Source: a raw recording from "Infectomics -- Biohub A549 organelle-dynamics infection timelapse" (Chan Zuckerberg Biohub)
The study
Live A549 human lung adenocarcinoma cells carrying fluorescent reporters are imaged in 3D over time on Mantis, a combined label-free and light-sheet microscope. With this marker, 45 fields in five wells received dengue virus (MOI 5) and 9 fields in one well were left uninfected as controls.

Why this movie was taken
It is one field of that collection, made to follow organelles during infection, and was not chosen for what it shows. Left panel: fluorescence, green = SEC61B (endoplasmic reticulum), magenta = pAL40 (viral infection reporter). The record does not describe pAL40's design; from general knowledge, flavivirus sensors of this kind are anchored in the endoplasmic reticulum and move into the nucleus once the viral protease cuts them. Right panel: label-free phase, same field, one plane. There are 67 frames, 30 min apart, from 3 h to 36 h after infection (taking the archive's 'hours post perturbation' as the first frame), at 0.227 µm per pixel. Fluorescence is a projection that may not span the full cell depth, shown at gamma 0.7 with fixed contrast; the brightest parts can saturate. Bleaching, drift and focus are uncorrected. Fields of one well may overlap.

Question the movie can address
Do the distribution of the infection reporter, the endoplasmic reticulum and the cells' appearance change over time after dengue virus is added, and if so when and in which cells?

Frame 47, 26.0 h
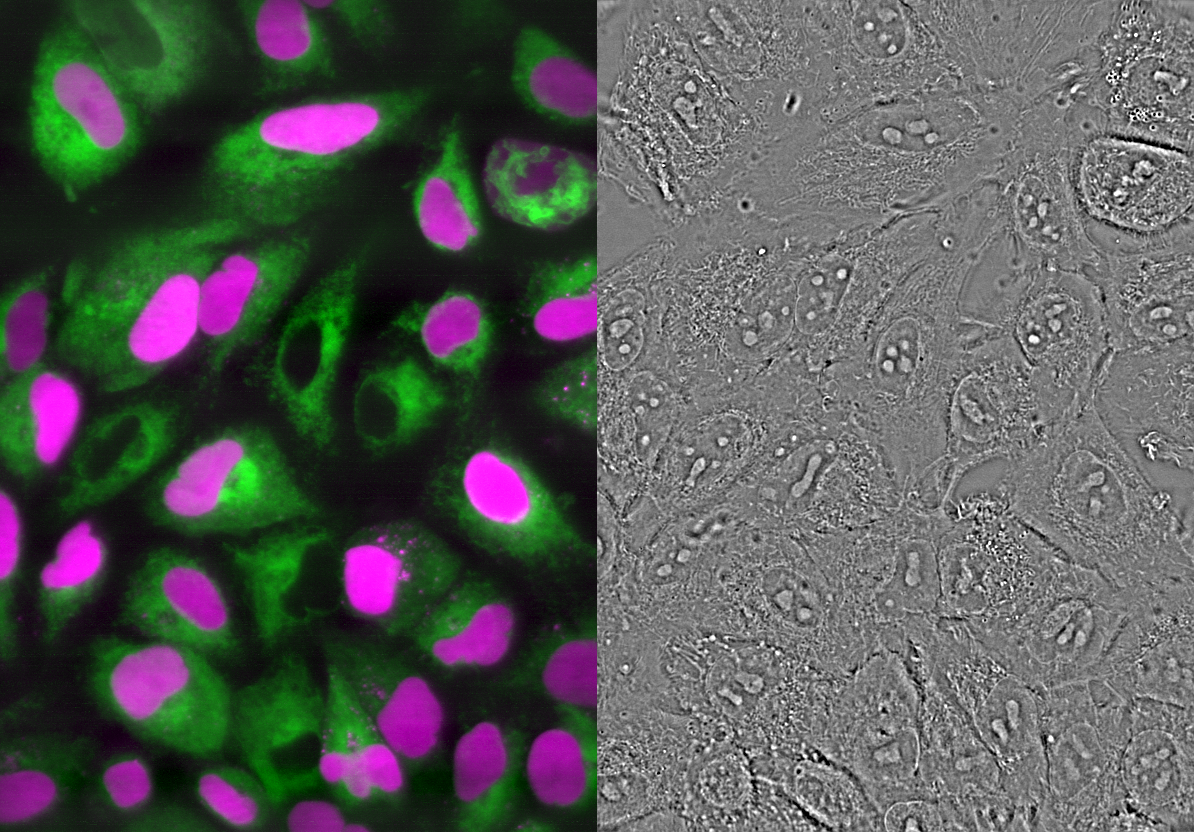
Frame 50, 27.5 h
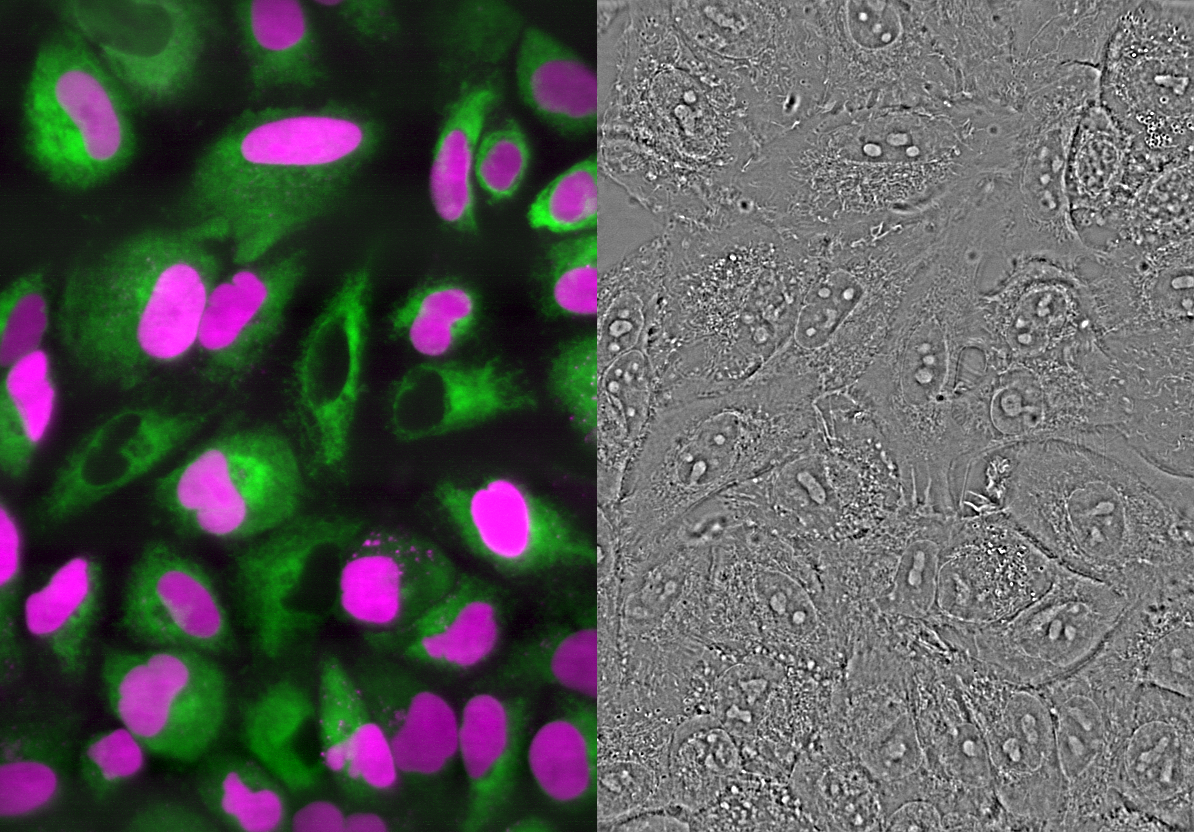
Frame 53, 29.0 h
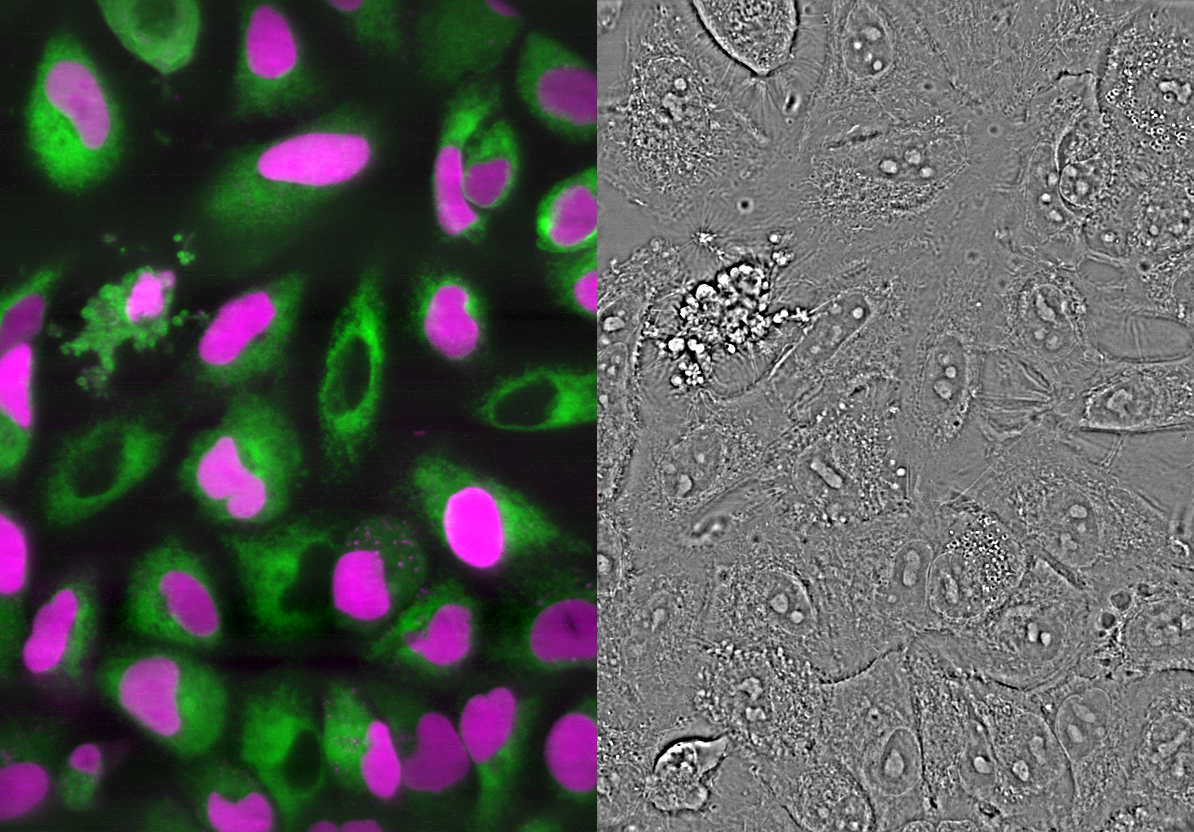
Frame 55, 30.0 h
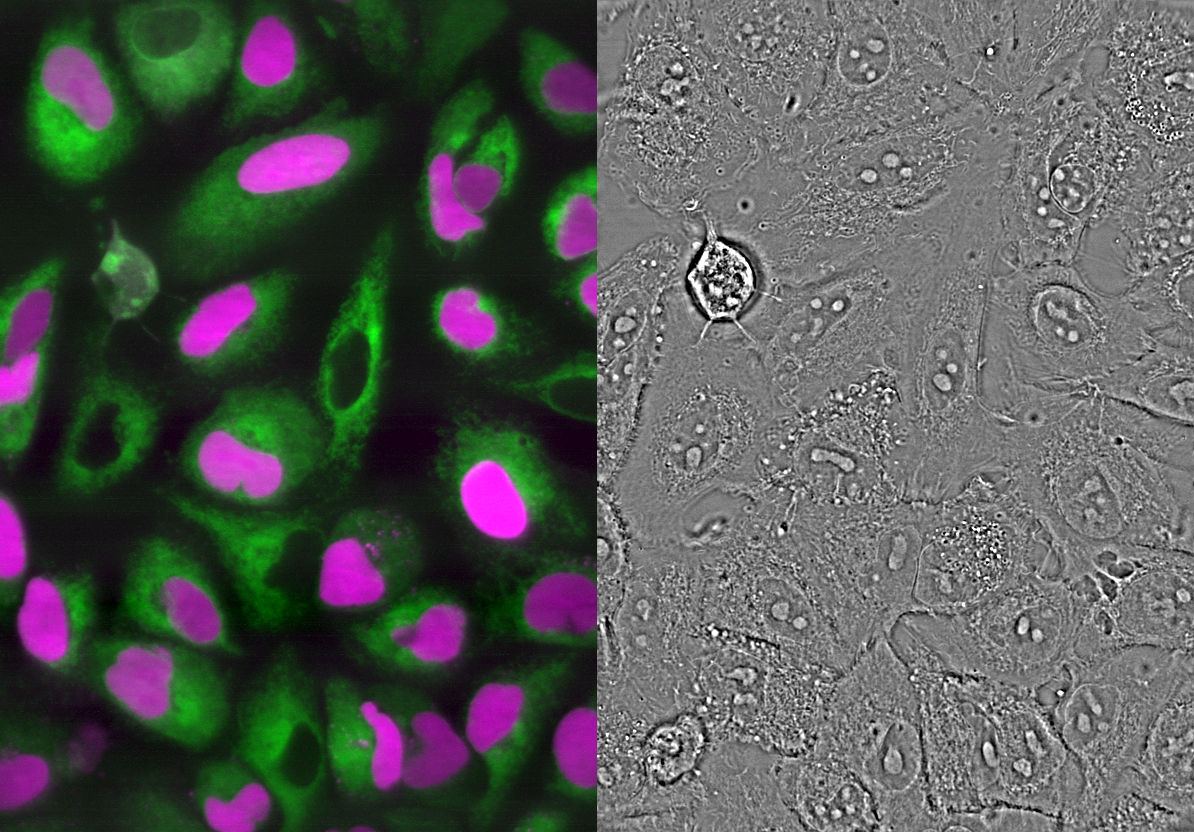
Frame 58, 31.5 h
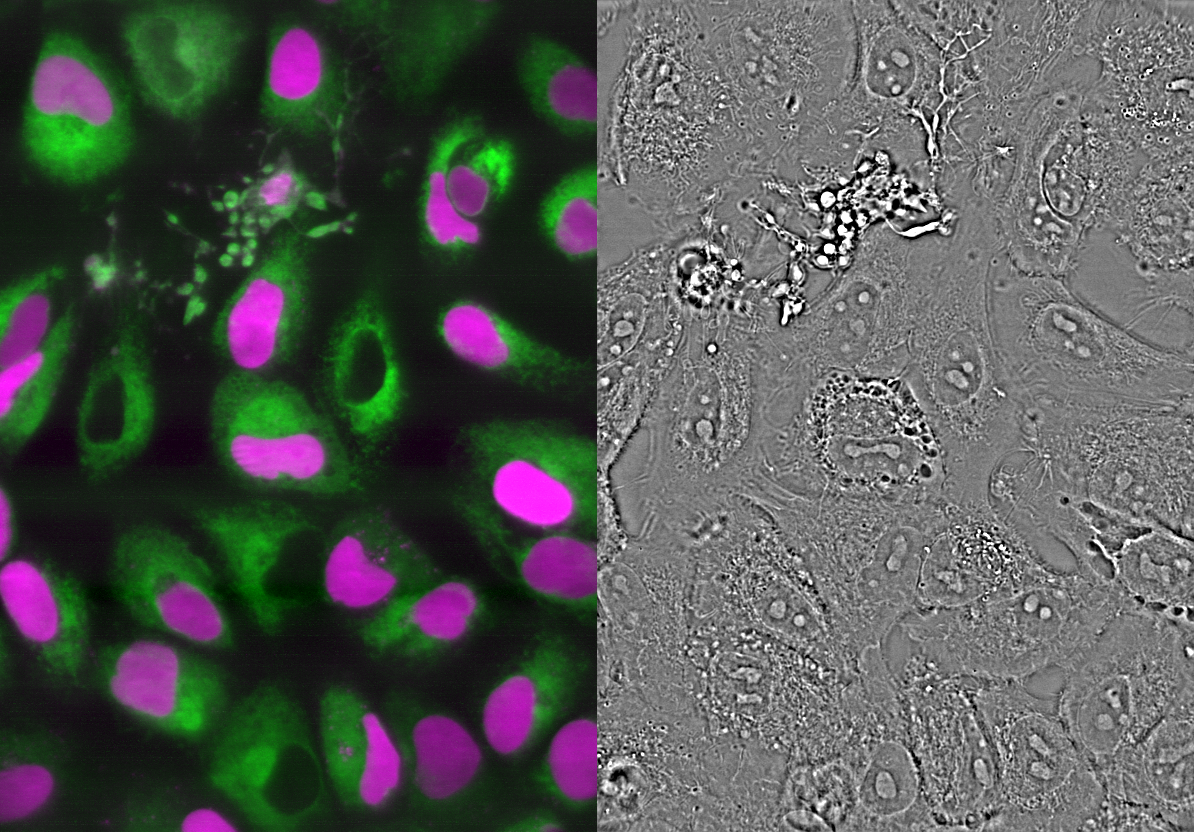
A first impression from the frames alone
Two of the four deaths may be sisters, dying about 3 and 5 h after their birth. Seen: a lower-left cell divides at 25.0-26.0 h into two small cells with pAL40-filled nuclei. Followed by position, the left one appears to be the cell contracting at 29.0 h, and the right one lies where the bottom-edge cell lyses by about 31 h. My 29.0 h note identified the first victim as the often-lobed lower-left cell, but that nucleus seems to persist higher up the left side to 36 h, so the identity needs correcting. Inference: late division in an infected cell may produce doomed daughters, or sisters share a death clock set by the mother's viral load. Both daughters of the earlier 18 h division appear to survive.

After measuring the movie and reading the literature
All four dying cells formed two sister pairs
In one film of dengue-infected lung cells the four cells seen to die were two pairs of sisters, each pair dying within two hours, but in other fields only two of six affected pairs lost both sisters by the time they were last seen, so a shared fate is not established.

What is missing comes first. The claim that sisters share a fate needs a full census of pairs, matched non-sister controls and allowance for the 36 h cut-off. None was done, and the partial repeat in other fields, 2 of 6 affected pairs losing both sisters, does not establish it.

What is seen is firm. A reporter-positive cell at the lower left rounds at 25.0 h, is in anaphase at 25.5 h and has given two separate daughters by 26.0 h. The left daughter is intact at 28.5 h and a corpse at 29.0 h; the right is intact at 30.0 h and a corpse at 30.5 h, each with loss of reporter and a jump in phase texture.

The other two victims are sisters too, which the first reader had not noticed. Their mother divided at 9.5 h, and the daughters moved apart before dying at 29.0 and 31.0 h. Thus 4 of 4 deaths make two families. Of about seven reporter-positive pairs followed by eye, two lost both cells, five lost none and none split; chance gives 0.02, computed after seeing the result. In one case a non-sister touching the first victim survived, while the sister 51 µm away died.

'Late division makes doomed daughters' is not general: one family died 3-4.5 h after separating, the other about 20 h after dividing, and daughters of other late divisions lived. A shared inherited state fits better but is no strict clock. One pair in A4 died 5.5 h apart and one in B2 about 4 h apart. Against this, another A4 pair split by at least 13 h, its micronucleated member surviving to 36 h, and three pairs in B3 and B2 had one sister alive at last view, after only 1-3.5 h more. With the discovery movie left out, chance explains the rest if 20-29% of daughters die (P = 0.14-0.27). No comparable corpse was seen in sampled frames of one uninfected field.

The cause is untested. Pair-1 sister nuclei had similar reporter brightness, but the brightest nucleus in the field lived, and the reporter does not measure viral genomes. Projection cannot create these events, since single-plane phase shows them, but it limits the brightness comparison.

A549 sisters exposed to a toxin tend to die the same way (PMC6039982). What is left as new is two such pairs in one dengue-infected field: a new case of a known kind, suggestive beyond this film.

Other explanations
Independent deaths paired by chance: about 30%. For: 2 of 6 elsewhere, incomplete sampling, post hoc test. Against: P = 0.02 in the main field, narrow gaps.

Late mitosis dooms daughters: about 10% as main cause. For: named pair dies 3-4.5 h after separation. Against: the other pair dies at 19.5-21.5 h, and daughters of reporter-positive mothers dividing at about 18, 20, 20.5 and 24.5 h survive to 36 h.

Neighbourhood effect (sisters lie near each other, or a corpse harms neighbours): about 12%. For: the second pair-1 sister is stretched onto the first corpse at f56, and the named sisters die side by side. Against: one touching non-sister in the main movie and one in A4 survive. Not tested statistically.

Artefact or identity error: about 3% for the main-movie pairs. Projection or averaging cannot make a cell round, split and then bleb, and single-plane phase shows the same events. Projection could hide an overlapped cell, and 30 min sampling could allow a swap of touching nuclei; pairs outside the main movie were often followed in every second frame or less, so their identities are less secure. Gamma, saturation and depth limits weaken the brightness comparison.

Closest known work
Nearest, opened: PMC6039982, A549 cells tracked in lineage trees under yessotoxin. Where both sisters die they tend to die the same way (Table 1), sister life spans are compared (Fig. 14) and pedigree sizes correlate. Same: cell line, sister comparison. Differs: toxin, not virus. Left as new: the two sister pairs dying in a dengue-infected field.
PMC9640912 (passages opened): live dengue protease reporter with ER marker in U2OS, single-cell onset times. Differs: the passages returned show no lineage analysis.
PMC6426761 (abstract only): inherited division and death times in CD8 T-cell families; not infection.
PMC6303304 (abstract only): sister correlations of division and apoptosis timing after drug.
PMC5180086 (abstract only): Zika causes mitosis abnormalities and apoptosis in neural progenitors.
Recalled, not retrieved: sister-correlated death times in TRAIL-treated cells.

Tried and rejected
Death detection from phase texture recovered the main-movie deaths but also flagged vacuolated living cells and mitoses; used only as a guide. 'Late division dooms daughters' rejected as a general rule: reporter-positive pairs from late divisions survive in the same field. Brightness as a death threshold rejected in the main movie: the brightest nucleus survives, with saturation as a limit. Deaths I could not assign to a birth inside the movie were left out of the pair count (A4 top right f57-58, A4 f66, B3 upper left f61, B2 left f63-64); any of them could add split pairs. No census outside the main movie, so no concordance rate is claimed.

